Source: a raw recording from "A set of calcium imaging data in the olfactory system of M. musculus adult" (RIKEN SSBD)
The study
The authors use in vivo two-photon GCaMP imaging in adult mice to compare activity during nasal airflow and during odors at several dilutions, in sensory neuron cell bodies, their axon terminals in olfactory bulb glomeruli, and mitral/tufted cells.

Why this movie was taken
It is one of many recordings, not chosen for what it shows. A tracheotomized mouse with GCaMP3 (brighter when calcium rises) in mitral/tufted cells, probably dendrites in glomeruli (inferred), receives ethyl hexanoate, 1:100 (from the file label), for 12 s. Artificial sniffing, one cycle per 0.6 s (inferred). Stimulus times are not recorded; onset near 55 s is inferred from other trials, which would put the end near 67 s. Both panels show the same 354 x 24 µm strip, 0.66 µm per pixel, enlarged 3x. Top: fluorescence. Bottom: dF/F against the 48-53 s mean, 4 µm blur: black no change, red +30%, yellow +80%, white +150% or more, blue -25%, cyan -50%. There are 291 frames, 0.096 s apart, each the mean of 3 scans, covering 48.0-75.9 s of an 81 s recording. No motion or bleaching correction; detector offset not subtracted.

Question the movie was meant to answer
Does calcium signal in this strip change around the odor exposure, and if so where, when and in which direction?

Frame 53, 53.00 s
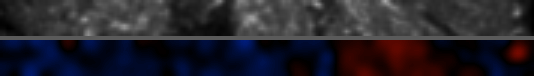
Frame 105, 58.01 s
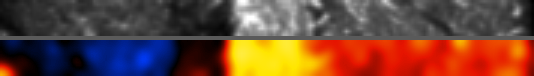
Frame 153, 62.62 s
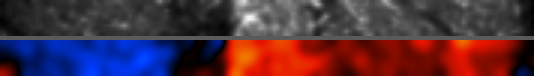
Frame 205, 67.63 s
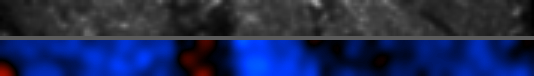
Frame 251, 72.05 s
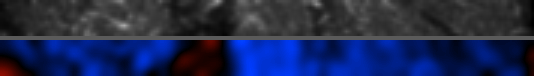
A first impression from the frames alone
One glomerular territory is strongly excited, silenced while odor continues, and partly reopens before odor ends. Seen: mitral/tufted dendrites across the gap respond first (about 54.8 s) and reach about +105%. The near part is below baseline by about 57 s and stays near −15 to −20% for much of the exposure, while the bordering territory stays excited. From about 64 s the suppression thins in sniff-timed steps, and it deepens again when the neighbour's excitation collapses near 67 s. Inference: strong early drive may recruit feedforward or lateral inhibition, or silence sensory axons by depolarization block. The partial reopening during odor favours a reversible gate or recovering input over simple exhaustion. If the neighbour's excitation were the only source of inhibition, its collapse should relieve this territory, but the territory sinks instead.

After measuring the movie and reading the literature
Strongly driven glomerulus falls silent, then partly reopens
In the smell centre of what is presumably one mouse, one input patch answered a strong fruity odor slightly ahead of its neighbour, fell below its resting level within about two to three seconds while the neighbour kept responding to every sniff, and then let growing sniff-by-sniff responses back in before the odor ended, in four of four trials; the shut-off is already known, its cause was not tested here, and only the gradual return was not found described.

First, what was not tested. Cause needs axon imaging, other dilutions, receptor blockers and a vapour trace for this glomerulus; none was available. All four trials are one strip, one odor, one strength, presumably one mouse.

Glomeruli pool the axons of sensory neurons sharing one receptor; mitral/tufted dendrites there carry the output. Here ethyl hexanoate at 1:100 had opposite outcomes some 50 µm apart.

Seen. The territory left of the dark gap responds first in four of four trials, though by only about one frame, and peaks near +157% in the main movie. Its near part crosses baseline 2.2-2.5 s after onset in four of four and sits at -24 to -26%, 84-91% as deep as its post-odor floor, while the neighbour stays excited at every sniff. From 7.8-10.2 s, sniff-locked transients return and grow in four of four, weakest in trial 15; the neighbour's amplitude shows no consistent trend. At odor end the territory drops to its floor for 4-5 s, then overshoots. The reader's observation stands, including the 64 s reopening; the peak and near-part depth are larger.

Against a simple story: the far-left part keeps a weak sniff rhythm, and a middle-right region also bumps up after odor. Display clipping touches under 1% of left pixels at peak and none during the suppression, offset subtraction deepens it, and the gap does not copy it. Averaging and smoothing blur timing but do not create the sign change. Axial motion could not be tested directly.

Inferred. Nearest is PMC11633753: collapse below baseline and delayed rebound in mitral/tufted dendrites under strong esters, present in axon terminals and resistant to GABA-B plus D2 block, attributed to depolarization block in the nose. That is the best reading here, about 55%. Against it: that paper's glomerulus lags at high strength while this one leads, no burst appears as the odor washes out, and other territories are also suppressed after odor. Lateral inhibition is supported by opposite trends during odor but poorly explains the silence after the neighbour has collapsed. The reader named both block and inhibition, hence partly supported.

What is left as new is the growing return under continuing odor, in one territory. Falling vapour could produce it, the source paper could not be opened, and the search was incomplete, so I rate true novelty at 0.22.

Decisive test: axon terminals of this glomerulus across dilutions and 5-60 s exposures, with a vapour sensor.

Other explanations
1. Lateral inhibition from the neighbour, easing as it declines (about 10% as main cause). For: left cycle means rise while the neighbour's fall, 4/4 trials. Against: after odor the neighbour is itself below baseline, yet the left stays at floor for 4-5 s. Not refuted, since excitatory drive is lost at the same moment.
2. Feedforward or presynaptic inhibition within the glomerulus (about 15%). For: early peak then undershoot is its expected shape. Against: PMC11633753 saw the collapse in axon terminals and after GABA-B/D2 block; PMC8059884 found M/T suppression nearly always accompanied by suppressed glutamate. Neither tested this glomerulus; GABA-A was not among the drugs in a check.
3. Transduction adaptation or after-hyperpolarization without block (about 18%). For: post-odor silence in other territories; no washout burst. Against: it should not fall below baseline in 2-3 s and then recover under continuing odor.
4. Falling vapour as the cause of reopening only. For: the excited territories' means decline through the odor. Against: neighbour's sniff amplitude is roughly flat. Not excluded; compatible with escape from block.
5. Artefact of motion, bleaching, clipping, glare or averaging (under 3%). Left phase lead over the neighbour is about 62-68 ms late in the odor, 4/4, with the gap at 3-21 ms, though below one frame and from sinusoid fits. Clipping, offset and gap checks in a check. Axial motion cannot be excluded directly, but would have to spare the gap and alternate sign beside an excited neighbour.

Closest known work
NEAREST: PMC11633753 (opened). SAME - mouse M/T glomerular dendrites, strong esters (ethyl tiglate, hexyl acetate), rapid fall below baseline during odor and delayed rebound after it; attributed by model to depolarization block in the nose. DIFFERS - other odors, GCaMP6f, primary glomerulus lags at high strength. LEFT AS NEW - the growing sniff-locked return during continuing odor; the passages read do not describe it, but I could not view its 60-s traces.
PMC8059884 (opened): SAME - biphasic excited-then-suppressed glutamate input (3.5% of pairs), stronger adaptation at higher strength. DIFFERS - odors of a few seconds; no late return in the passages read.
PMC11908152 (opened): SAME - sensitive glomeruli give smaller M/T responses at high strength. DIFFERS - explained by inhibition; says this is not rapid adaptation.
PMC4585128 (opened): SAME - habituation after 30-s odor is peripheral. DIFFERS - later test pulses, not the course within the odor.
PMC5719977 (opened): SAME - mitral cells under continuous odor, Thy1-GCaMP3. DIFFERS - adaptation; no silencing and return in the passages read.
PMC13116878 (opened): glomerular background activity partly airflow-driven; supports reading below-baseline as lost background firing.
PMC6397952 (opened): concentration-change responses; different question.

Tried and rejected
- Corrections to my first draft: '3.6% clipped in the worst frame' was the worst image column; the worst frame is 0.7-0.8%. 'Growth from 6-8 s' became 7.8-10.2 s under a fixed criterion. 'Overshoot only in this territory' was too strong (middle-right bump).
- Single-exponential collapse fits gave unstable time constants (0.9-1.8 s) and impossible asymptotes, and one neighbour offset fit failed: not used to argue an abrupt input stop.
- Two halves as separate glomeruli: the near half crosses baseline 0.3-0.7 s earlier and loses more rhythm; onset is shared. Not resolved.
- Glare or shared motion for the late modulation: rejected by phase and gap controls.
- The reader's argument from the neighbour's collapse: weakened, because excitation is lost in all territories together and they mostly fall below baseline.
- Two last searches were refused for lack of budget, so the novelty search is incomplete.

